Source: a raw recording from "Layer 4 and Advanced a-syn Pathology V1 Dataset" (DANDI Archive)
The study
Alpha-synuclein preformed fibrils, which seed Lewy-like aggregates, were injected into mouse primary visual cortex (V1). Neuronal calcium was then imaged in vivo, in layer 4 at 3-6 months and in another mouse line at an advanced stage.

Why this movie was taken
It is one of many runs collected to follow V1 activity after injection; nobody chose it for what it shows. It is a spontaneous run, with no visual stimulation described, in live Scnn1a-Cre:GCaMP8s mouse 1086, 3 months after injection. The file does not say whether this mouse got fibrils or was a control. Two-photon imaging shows GCaMP8s, targeted mainly to layer 4 excitatory neurons; it brightens when they fire and does not label aggregates. Left: fluorescence, fixed contrast. Right: same field, dF/F above each pixel's 30th percentile in this clip, black 0% to white +62%; decreases are not shown, fine speckle is noise and embossed edges are tissue motion. The clip is a 59.6 s excerpt (raw frames 2203-2802 of 3005, 10 Hz), 4 raw frames averaged into each 0.4 s frame, so fast events are blurred. Frames were downsized, smoothed and rigidly aligned (shifts up to 2 px); bleaching is uncorrected. Scale is not recorded; orientation may be rotated or mirrored.

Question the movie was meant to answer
What spontaneous calcium activity, if any, do labelled V1 neurons show in this mouse, and how is it distributed across cells and time?

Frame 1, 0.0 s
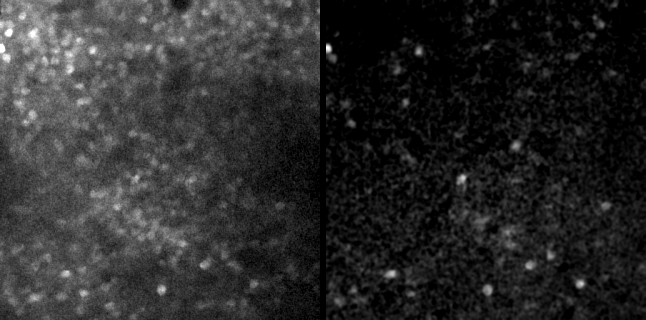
Layer 4 excitatory neurons in V1 receive thalamic input carrying visual signals and excite one another and the layers above. With no stimulus described, their firing here should reflect ongoing thalamic drive, recurrent cortical input and behavioural state. Each spike opens voltage-gated calcium channels; calcium binds GCaMP8s and the soma brightens, then fades over some hundreds of milliseconds as calcium is cleared, so each 0.4 s frame sums over brief bursts. The experiment asks whether such activity persists and how it is shared among cells three months after injection. Aggregates are unlabelled and this mouse's treatment is unknown, so pathology cannot be read from the signal.

At this moment the network is sparsely active. Many somata are visible in uneven patches, but only about a dozen stand clearly above their own baseline, scattered and mostly separated by quiet neighbours. Many cells in the brightest patch show little dF/F, so their brightness probably reflects high indicator expression or resting calcium rather than current firing. A faint, diffuse rise over the lower part of the central patch and the lower right, absent from the upper field, may be neuropil or out-of-focus cells. The dim regions could be vessel shadow, weaker expression or a different depth, and the small round void is probably a vessel. One frame cannot tell whether the active cells are just starting to fire or are already decaying.

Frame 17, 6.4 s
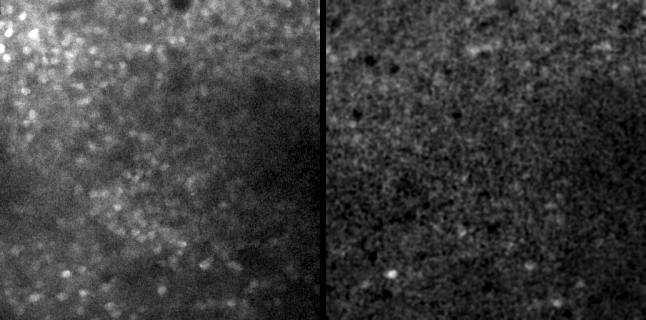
Firing is passing between individual layer 4 neurons rather than sweeping through the population. Of the cells active at the start, the central one and one near the lower right lost most of their signal within about 1.2 s, as expected when a burst ends and calcium is cleared. Another neuron, on the left, brightened abruptly at 2.4 s and faded over the next few seconds; several others, in the upper field and lower right, rose at about 2.4 to 3.2 s too, so some input may have been shared. A lower-left neuron stays bright throughout, so it probably keeps firing, although slow calcium clearance could contribute.

The diffuse signal between somata flickers, falling lowest at about 4.4 s, and at 6.4 s is raised about 10% across most of the field. That could be shared synaptic and dendritic activity in the neuropil, perhaps a shift in cortical state, but small depth movement or illumination changes would look similar. Dark spots in it are mostly neurons that have been quiet since the start and rise less than their surround, so those somata are not joining in firing; only one or two, such as a lower-centre cell, were active earlier and have since fallen to baseline.

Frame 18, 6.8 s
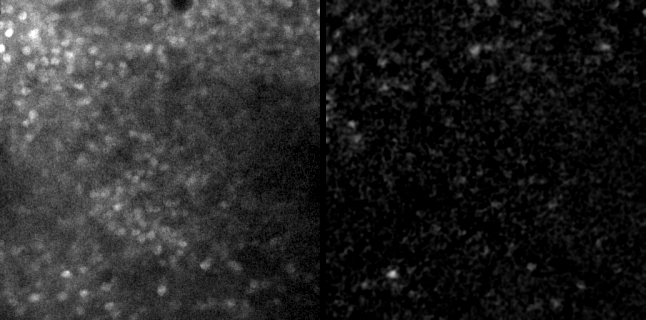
The rise shared across the field ends within about 0.4 s, leaving only a few layer 4 somata above their own baselines. If it was neuropil calcium, dendrites and axons would have lost their common drive together, perhaps as a brief active cortical state ended. So quick a fall is at the fast end of what GCaMP8s clearance allows, and it includes areas with few visible cells, so a brief depth or illumination change is at least as plausible.

The lower-left neuron barely changes through this drop, which supports its signal being its own firing rather than part of the shared rise. An upper neuron and a pair at the left also remain modestly active, now clearer against the quiet surround, while two lower-right cells dim. The previously silent somata no longer stand out as dark spots because their surroundings have fallen to baseline; there is no sign that they resumed firing.

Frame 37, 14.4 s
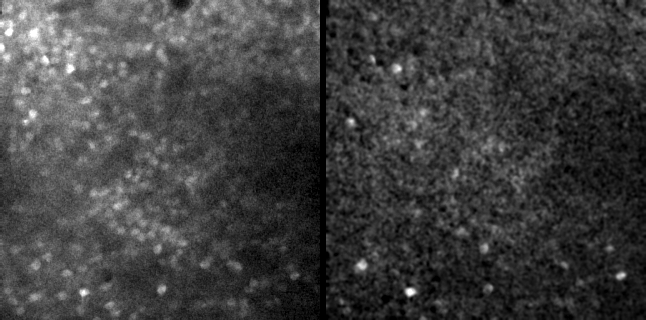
Layer 4 neurons continue to fire in brief, scattered episodes, with the active set turning over within seconds. The lower-left neuron declines slowly from 8.0 s and is near baseline by about 10 s, so its firing was a bout, not the sustained activity I suggested; a decay this slow suggests dwindling spikes, not one burst. In the central patch one neuron rises at 8.0 s, is brightest at 9.2 s alongside a few neighbours, and fades over the next second or two. That small group could share input, but a single coincidence does not show a connected ensemble. At about 10 s activity moves on: neurons near the upper edge, at the lower right and at the lower left brighten in turn and are weaker by 12 s.

The diffuse signal rises at 10.0, 11.2 and 12.4 s, then jumps within 0.4 s at 14.4 s, with slightly more over the left and centre. It may include neuropil input during another active state. Paired bright and dark edges in the upper left reveal small tissue movement, so the bright cells there are doubtful. The lower-right neuron is more convincing because it was already building from 12.0 s. Two lower-left neurons seen active earlier also brighten again, consistent with repeated bouts.

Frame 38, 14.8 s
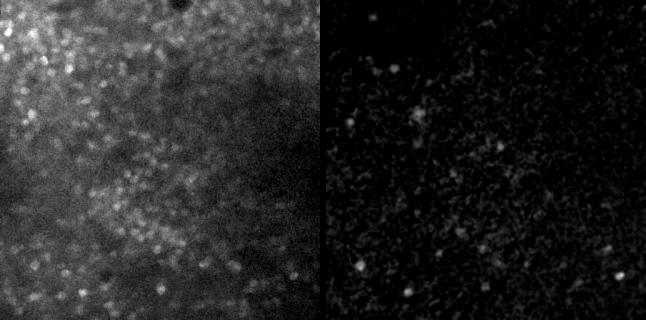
The shared rise collapses again within about 0.4 s, while several layer 4 somata stay above baseline, so their calcium does not simply follow the diffuse signal. Many cells shift slightly in the same direction as it ends, and the bright and dark edges in the upper left disappear, but the shift is well under a cell's width; an equally small shift a second earlier brought no drop, and the collapse at 6.8 s came with almost none. The displacement therefore does not explain the loss. The somata also lose contrast against their surround along with the field, about two-thirds as much, which neuropil alone would not do to quiet cells; a change in illumination or detection probably contributes, with falling neuropil drive on top.

The lower-right neuron and one of the lower-left pair hold most of their signal, supporting genuine bouts; the other lower-left cell dims markedly, perhaps as its burst decays. A left-central soma and one in the central patch now stand out, mainly because their surroundings have quietened. One upper-left neuron remains dimmer but without a dark partner, so some of its signal may have been firing.

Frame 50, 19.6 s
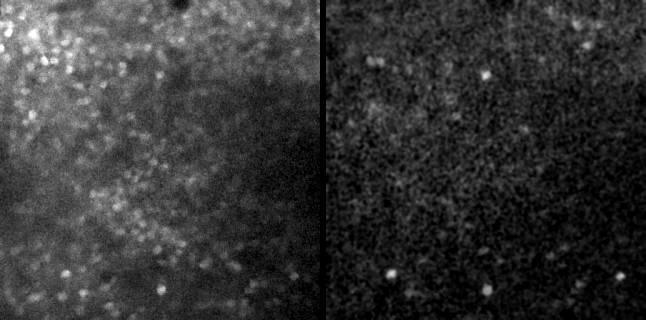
Layer 4 neurons are still firing in separate bouts, and the set of active cells has largely turned over within five seconds. The clearest is an upper-central neuron, silent at first, which builds from about 16.4 s, peaks at 18.0 s and then fades. A rise this slow for GCaMP8s suggests calcium building up over repeated spikes, not a single burst. On the left, one soma flares at 16.4 s and is quiet by 19.6 s. It lies close to the soma noted at 14.8 s, so a near neighbour probably took over.

The lower-right neuron dims and then recovers by 18.8 s, a second bout. The lower-left neuron that was bright through the first seconds, and a lower-centre one also active at the start, brighten again later and stay active after the lower-left pair of 14.4 s has faded. Both were at baseline in between, so these are repeated bouts of the same cells.

The diffuse signal rises and falls repeatedly, dipping deepest at 18.8 s while several somata stay bright. That further favours small depth or illumination changes, though neuropil input may contribute.

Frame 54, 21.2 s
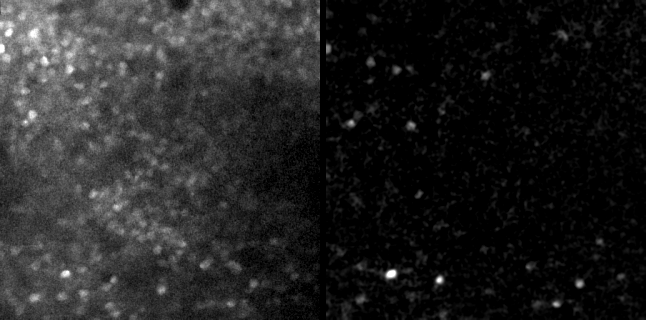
Layer 4 activity keeps turning over cell by cell, with bouts starting and ending independently even among nearby neurons. The lower-centre neuron fades over about a second, consistent with calcium clearance as firing stops, while the lower-right one loses about half its signal and then holds a weaker level, so it probably still spikes a little. Meanwhile the lower-left neuron in its second bout brightens further, so it is probably still spiking strongly. Between it and the fading lower-centre cell, a neuron faint at 20.4 s is bright by 20.8 s, the fast rise expected of a burst. A cell nearer the lower right, weakly active a few seconds ago, rises and starts to dim again within about 1.2 s.

Two left-side somata also brighten from about 20.4 s and remain active. Their similar timing could reflect shared input, but one coincidence is weak evidence.

The diffuse signal partly recovers, then collapses across the field at 21.2 s while these somata persist. Such an abrupt loss again suits a small depth or illumination change, although neuropil drive may also have fallen. The persistent somata cannot be explained by that shared signal alone.

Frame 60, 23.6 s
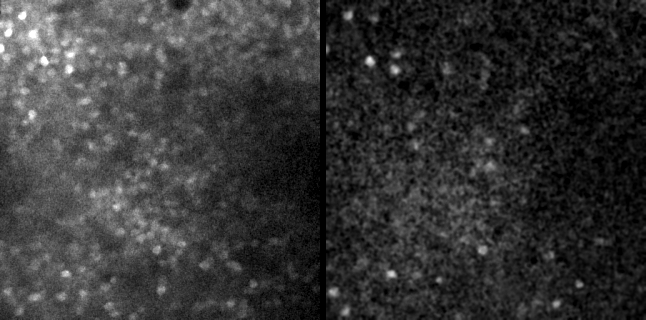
Layer 4 activity shifts from the lower-left neurons to a small upper-left group, while a shared rise builds late. The neuron beside the strong lower-left cell loses its signal over about 1.6 s, slow enough that some spiking probably continued as its bout ended. The lower-left cell itself weakens from 22.4 s and drops clearly by 23.6 s, ending its second bout. The left-side somata that brightened together also fade by 22.8 s.

In the upper left, one neuron flares at 22.8 s. A neighbour that has been modestly raised since about 21 s then looks brighter at 23.2 s, and another farther up at 23.6 s, but much of that apparent recruitment is the shared rise added to signals that hardly change. So the only clear new firing here is the first flare, and movement warrants caution.

The diffuse signal flickers, bottoms out at 22.4 s, then climbs over 1.2 s, strongest over the left and centre, as a few central and lower somata appear. This gradual, uneven climb suits neuropil input better than the abrupt collapses did, although a slow depth drift could also produce it.

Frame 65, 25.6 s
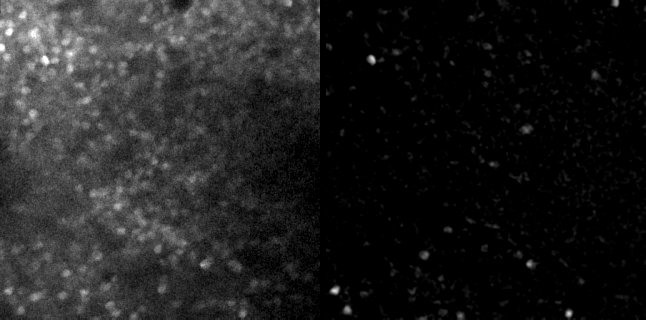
Layer 4 activity becomes sparse and scattered again as the upper-left group separates: the neuron that flared first fades by 24.4 s, while the neighbour that was already modestly raised stays active, slightly stronger at 24.8 s, and is soon the only bright cell there. This divergence argues against one sustained shared drive, although movement could affect the smaller changes.

The strong lower-left neuron returns nearly to baseline over about 1 s, as expected when spiking stops and calcium is cleared. Two neurons nearer the lower-left corner remain active. A lower-centre soma emerges gradually from 24.8 s, probably through repeated spiking, whereas a lower-right soma flares abruptly at 25.2 s, more like a burst, and at 25.6 s dims no more than its surroundings. Another near the lower-right edge builds from 24.4 s and persists.

The diffuse rise subsides over about 1.2 s, still compatible with falling neuropil input. It briefly recovers, then vanishes almost everywhere at 25.6 s, a collapse that again suits a depth or illumination change. The surviving somata therefore probably reflect their own firing.

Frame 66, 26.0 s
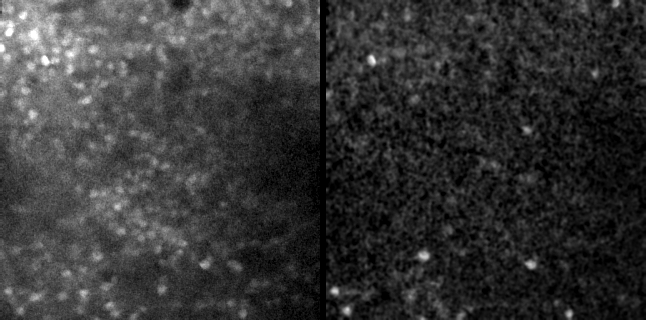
The same few layer 4 neurons keep their calcium raised while the diffuse signal returns across the field within 0.4 s, so no new population of cells has been recruited. GCaMP8s can rise that fast with neuropil input, but a near-complete loss followed at once by a broad return, including where few cells are visible, fits a brief depth or illumination change better than calcium being cleared and refilled everywhere.

The upper-left neuron stays bright and the lower-centre soma brightens further, probably through continued spiking, although the shared rise adds to both. The lower-right soma also holds most of its signal, so its burst is fading slowly or is being prolonged by a few more spikes. Of the two neurons near the lower-left corner, one dims despite the rising background, as does a soma at the upper-right edge. Their firing has probably slowed, so bouts are still ending cell by cell.

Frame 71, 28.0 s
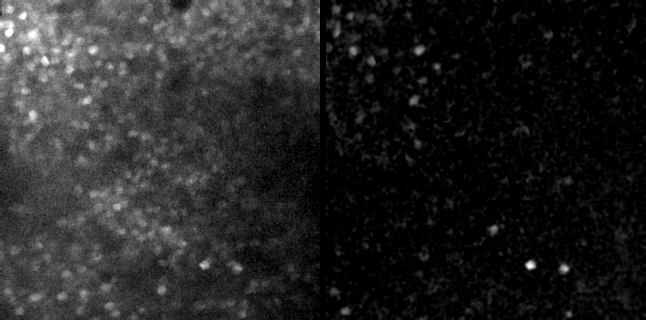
A cluster of upper-left layer 4 neurons becomes active together, while a second, smaller site lower in the field keeps firing. About eight somata emerge around the previously lone upper-left neuron by 26.4 s. That neuron fades as others strengthen: two are brightest at 27.2 to 27.6 s, and one lower in the group peaks at 27.6 s. Shared input or local excitation could recruit them in this order. Their positions hold steady and several stay raised at 28.0 s, so sideways movement is unlikely, but a lasting focus shift could also reveal neighbours together.

Lower right of centre, one neuron brightens further at 26.4 s and its neighbour joins by 26.8 s; both stay bright, probably through continued spiking. A soma farther left loses most of its signal within 0.4 s, and one at the lower edge fades more slowly from 26.8 s.

The diffuse signal drops across the lower field at 26.8 s, recovers, then collapses everywhere at 28.0 s, which also lowers the cluster's apparent activity.

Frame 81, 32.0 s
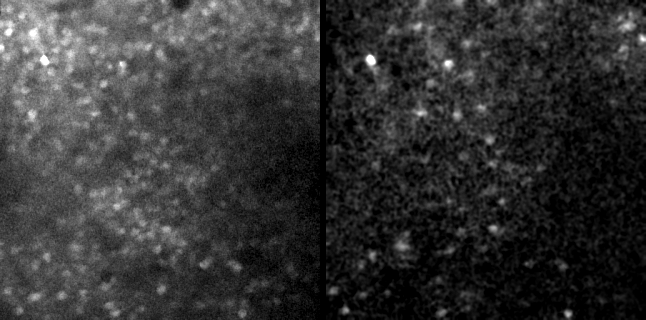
The upper-left layer 4 group breaks up and activity passes to other neurons. Its brightest member, near the group's inner edge, strengthens to about 29.4 s, fades from 30.0 s and by 31.2 s has sunk to the level of its quiet surroundings, so its bout ended. To its left, the neuron that was alone in this region at 25 s declines to a low level by 29.6 s, then brightens strongly from 31.2 to 32.0 s, probably as repeated spikes add calcium in a new bout. Of the pair lower right of centre, one fades by 28.8 s but flares again at 30.4 s, while the field is at its darkest, good evidence of its own burst; the other fades from 29.2 s. One lower-edge neuron flares briefly at 28.8 s; another near the lower-left corner stays active much longer.

The diffuse signal bottoms out at 30.4 s, then climbs unevenly over about 1.6 s, strongest in the upper and central field. Several quiet somata emerge there by 32.0 s, as do cells at the upper-right edge. That pattern fits shared input raising neuropil and recruiting neurons, but a slow depth drift could also swap which cells are visible.

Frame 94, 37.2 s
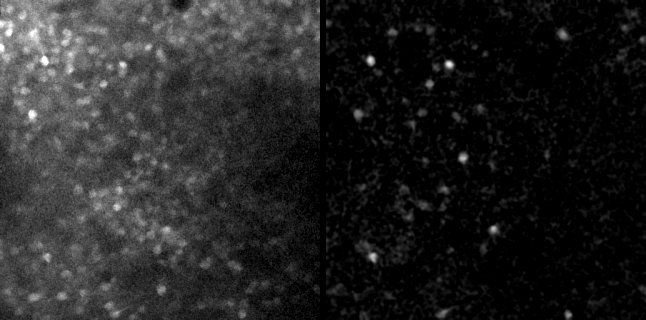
Layer 4 activity spreads into a loose set of upper and central neurons, several firing in long, overlapping bouts, and between 33 and 36 s more cells are raised at once than at any earlier time. The upper-left neuron and an upper-central one stay bright for over 5 s, far longer than GCaMP8s decay after one burst, so both probably keep spiking. Between and below them, one neuron peaks by 33.6 s and fades by 36.4 s, while a central one emerges at about 33 s, is brightest near 36 s and then holds most of its signal. A left-side cell builds slowly to 35.6 s. Shared input could favour this group, but their separate timing argues against synchronous firing and against a simple depth drift revealing them together.

Lower in the field, one soma rises from 32.8 s and is nearly lost by 37.2 s; a neighbour brightens at 35.6 s and persists. A lower-edge neuron and one near the lower left also fire for several seconds.

The diffuse signal jumps at 34.0 s and stays high to about 35.6 s, then almost disappears by 37.2 s. Neuropil drive may have fallen, but depth or illumination could also lower the somatic signals. A new upper-right neuron brightens against that drop, which supports its own burst.

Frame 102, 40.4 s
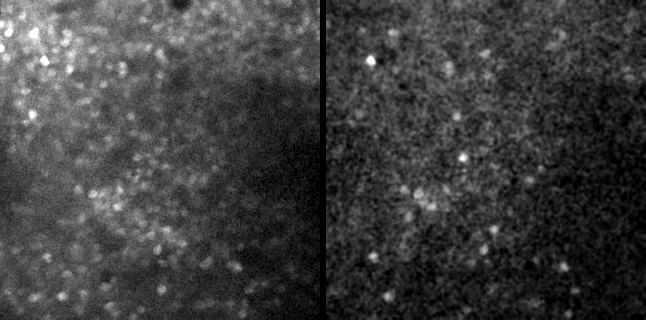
The loose upper set of layer 4 neurons comes apart as its members end their bouts at different times. The upper-left neuron stays bright throughout, now for roughly 8 s, and the central one dims only briefly at 40.0 s. Both are probably still spiking, although slow calcium clearance cannot be excluded. The upper-central neuron and its neighbour fade over 2 to 3 s, slowly enough to suggest dwindling spikes. The new upper-right neuron holds until about 38.0 s, weakens by 38.8 s and partly returns near 40 s, so it fired in short repeated bouts. A nearby upper-central cell emerges at 38.4 s, peaks at 39.2 s and then declines.

Lower in the field, a lower-right soma flares at 38.4 s and again at 39.6 s; another farther right and one near the lower-left corner become clear by 39.2 s and persist.

The diffuse signal dips by 40.0 s, then rises steeply within 0.4 s, strongest over the upper and central field. Two central-patch somata brighten with it, perhaps through shared input, but a depth or illumination change could contribute.

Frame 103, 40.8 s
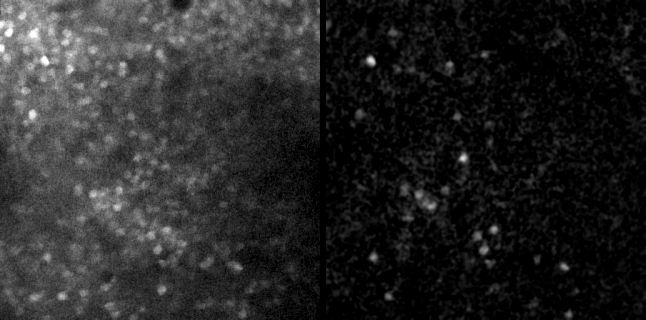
Layer 4 firing carries on in a few scattered neurons while the diffuse signal collapses across the field within 0.4 s. The loss spans areas with and without visible cells and reverses the rise of a moment ago, so a brief depth or illumination change remains at least as likely as neuropil losing its drive.

The upper-left and central neurons remain the strongest, and their slight dimming is no more than their surroundings lose, so their bouts probably continue. The two central-patch somata also stay above baseline, which supports some firing of their own rather than only the shared rise, although lingering calcium could contribute. Lower right of centre, a neuron next to two already active cells brightens against the drop, the best evidence here for a new burst; shared local input could explain the grouping, but one coincidence is weak evidence.

The neuron near the lower-left corner looks much dimmer, but it too loses only what the field loses, so it has probably not stopped spiking. A faint cell right of centre is lost, and whether it stopped cannot be separated from the shared fall.

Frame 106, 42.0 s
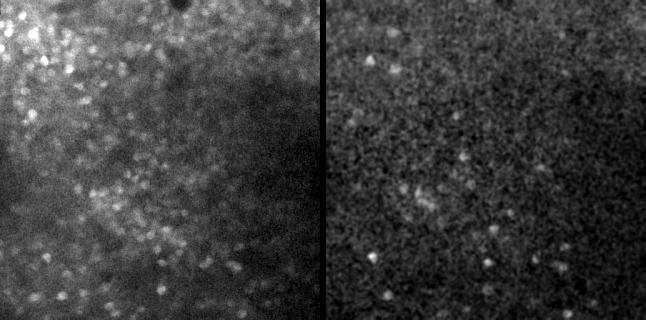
Layer 4 activity moves on to the close neighbours of cells that were already firing, and most of these changes come before the diffuse signal returns. Beside the long-active upper-left neuron, one neighbour brightens briefly at 41.2 s and is nearly gone by 41.6 s, as after a short burst, while a second strengthens to 42.0 s. Lower right of centre, two of the three grouped cells fade as the soma just below them builds by 41.6 s. Local excitation or shared input could link such neighbours, but two handovers are weak evidence.

Both neurons near the lower-left corner brighten by 41.6 s while the upper field is at its darkest, so the shared signal cannot account for that rise and both are probably spiking more. The central neuron weakens steadily, even against the late rise, so its long bout is probably ending.

At 42.0 s the diffuse signal rises across nearly the whole field within 0.4 s. Few new somata appear, so depth or illumination change remains as likely as neuropil input.

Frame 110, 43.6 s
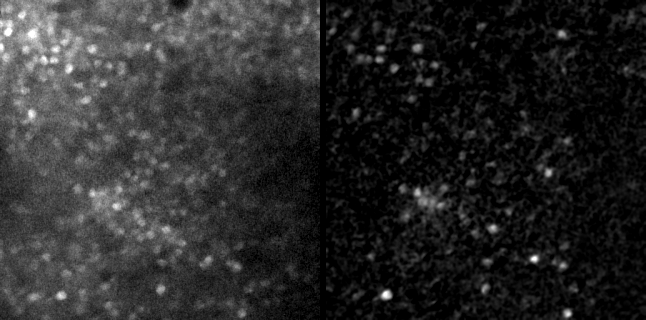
A group of upper-left layer 4 neurons becomes active together again, as at 26 to 28 s, which strengthens the case that this region shares input or local excitation. A few appear at 42.8 s, about ten are raised by 43.2 s, and most persist at 43.6 s. Possible slight movement at 42.8 s means a focus shift could still help reveal them. The long-active upper-left neuron fades as its neighbours rise, so its bout of roughly 10 s is probably ending, and the central neuron is nearly lost.

Elsewhere cells act separately. One of the lower-left pair falls silent within about 0.8 s while the other strengthens, and a lower-right neuron brightens. Upper-right and right-central somata emerge at 42.8 s and persist.

The diffuse signal recovers mainly in the upper field, then collapses everywhere at 43.6 s. The central patch keeps a local haze around its somata, more suggestive of active neuropil or out-of-focus cells than of the field-wide flicker.

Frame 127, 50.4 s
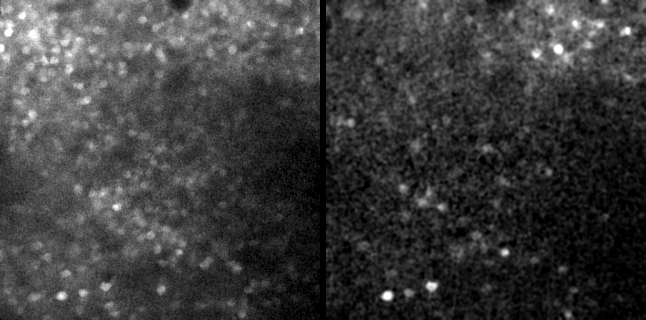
Layer 4 activity moves from the upper-left group to a new upper-right cluster after a quiet interval. Most of the upper-left cells fade between 43.6 and 46.0 s, as their bouts end, although the deep field-wide drop from 45.2 s exaggerates this. One upper-right neuron flares by 48.0 s and is weak by 49.2 s, a short burst. At 50.4 s about eight other somata nearby rise together within 0.4 s amid a local diffuse rise. Such regional brightening, clear in raw fluorescence too and far above what the rest of the field gains, cannot be a field-wide illumination change; it suits shared input driving cells and neuropil, but a focus shift could also reveal neighbours together.

The strong lower-left neuron stays bright throughout, even as the background collapses, so it is probably still spiking. A neighbour is strongest at about 48.8 s and then dims, while the next cell along is bright by 50.4 s, a handover that may reflect local excitation. Central-patch somata persist more weakly, though their haze is lost, and a soma lower right of centre starts a lasting bout by 48.0 s.

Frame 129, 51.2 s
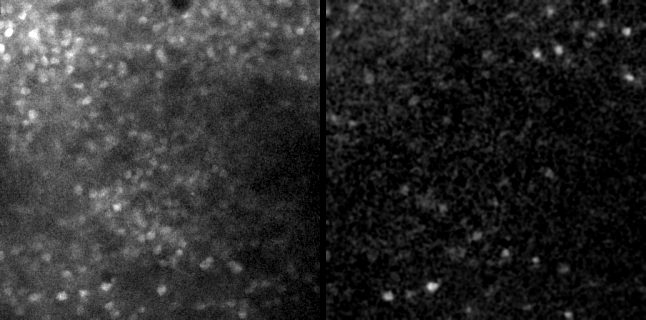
The upper-right layer 4 cluster breaks up within 0.8 s. Its local diffuse rise has about halved by 50.8 s and is gone by 51.2 s, and its weaker members fade, but two neighbouring somata dim more gradually and one near the edge keeps well over half its signal. The shared part of this activity was therefore brief, and the survivors probably carry their own firing or calcium still being cleared. The diffuse signal also falls across the rest of the field, so lost neuropil drive cannot be separated from a depth or illumination change.

The neuron at the right edge, just below the cluster, that flared at 48.0 s brightens again at 51.2 s against that fall, good evidence of a second burst.

Lower in the field, the soma lower right of centre weakens by about a third at 50.8 s and then stays raised, so its bout is waning but not over. The long-active lower-left neuron stays bright until then and dims clearly at 51.2 s, while the cell that became active nearby holds its signal, which suggests the two are firing independently.

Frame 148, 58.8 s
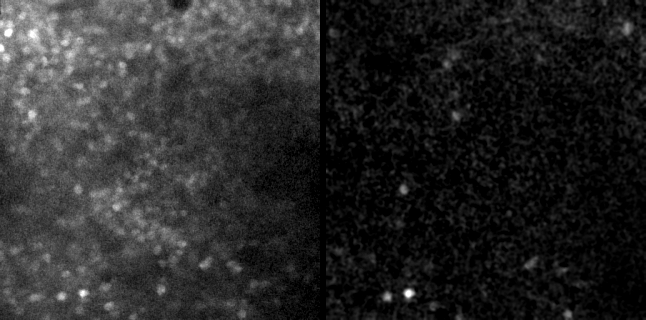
Layer 4 firing ends the excerpt much as it began, in separate bouts with few cells active at once. The upper-right neurons fade and the cluster is gone by 55.2 s, though a cell at the edge is raised again from 56.0 s. The long-active lower-left neuron weakens around 54 and 56 s but is bright between and after, so the dimming at 51.2 s was a lull in repeated firing, not the end of its bout. The cell that became active beside it fades over about 2 s and is nearly silent by 53.6 s. The neuron lying between them, active at 48.8 s and quiet at 56.4 s, becomes bright at 57.2 s just as the long-active cell returns to full strength, with a local diffuse rise around them, and stays strong to 58.8 s. The two fire together here, not in alternation, which suits shared local input.

A soma at the left of the central patch is active by 55.2 s, peaks at 57.2 to 57.6 s and then declines, probably after several seconds of spiking. A lower-right neuron fires from 55.6 to 57.2 s, strongest at 56.4 s.

The diffuse signal is broad at 53.6 s and nearly absent at 56.4 to 57.6 s while these somata fire, so their activity is largely separable from it. Its origin, neuropil or depth change, remains unresolved.

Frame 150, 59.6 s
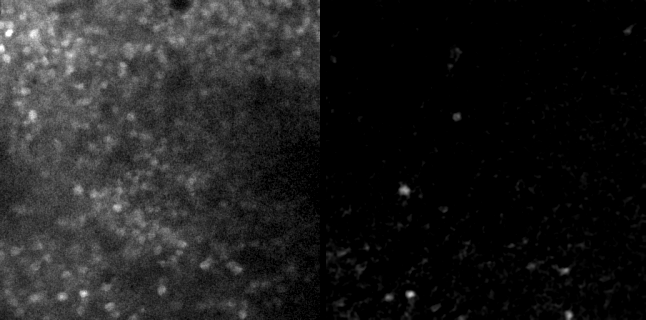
Layer 4 firing continues in a handful of separate neurons as the remaining faint diffuse signal disappears within 0.4 s and stays low. The soma at the left of the central patch holds or slightly strengthens against that loss, so the decline I described after 57.6 s was probably not the end of its bout. An upper-central neuron and one at the lower edge also persist. The brightest lower-left neuron and its neighbour dim over 0.8 s, as expected if spiking slows and calcium clears, although the shared drop exaggerates this. Lower right, one soma brightens at 59.2 s and then fades as the next one rises. Distorted outlines at 59.6 s suggest slight movement, so that handover is uncertain.

Overall, this excerpt shows sparse, bout-like activity that changes hands within seconds, with occasional regional clusters, notably twice in the upper left. The field-wide fluctuations remain of mixed or unknown origin, and nothing here indicates whether fibrils affected these neurons.

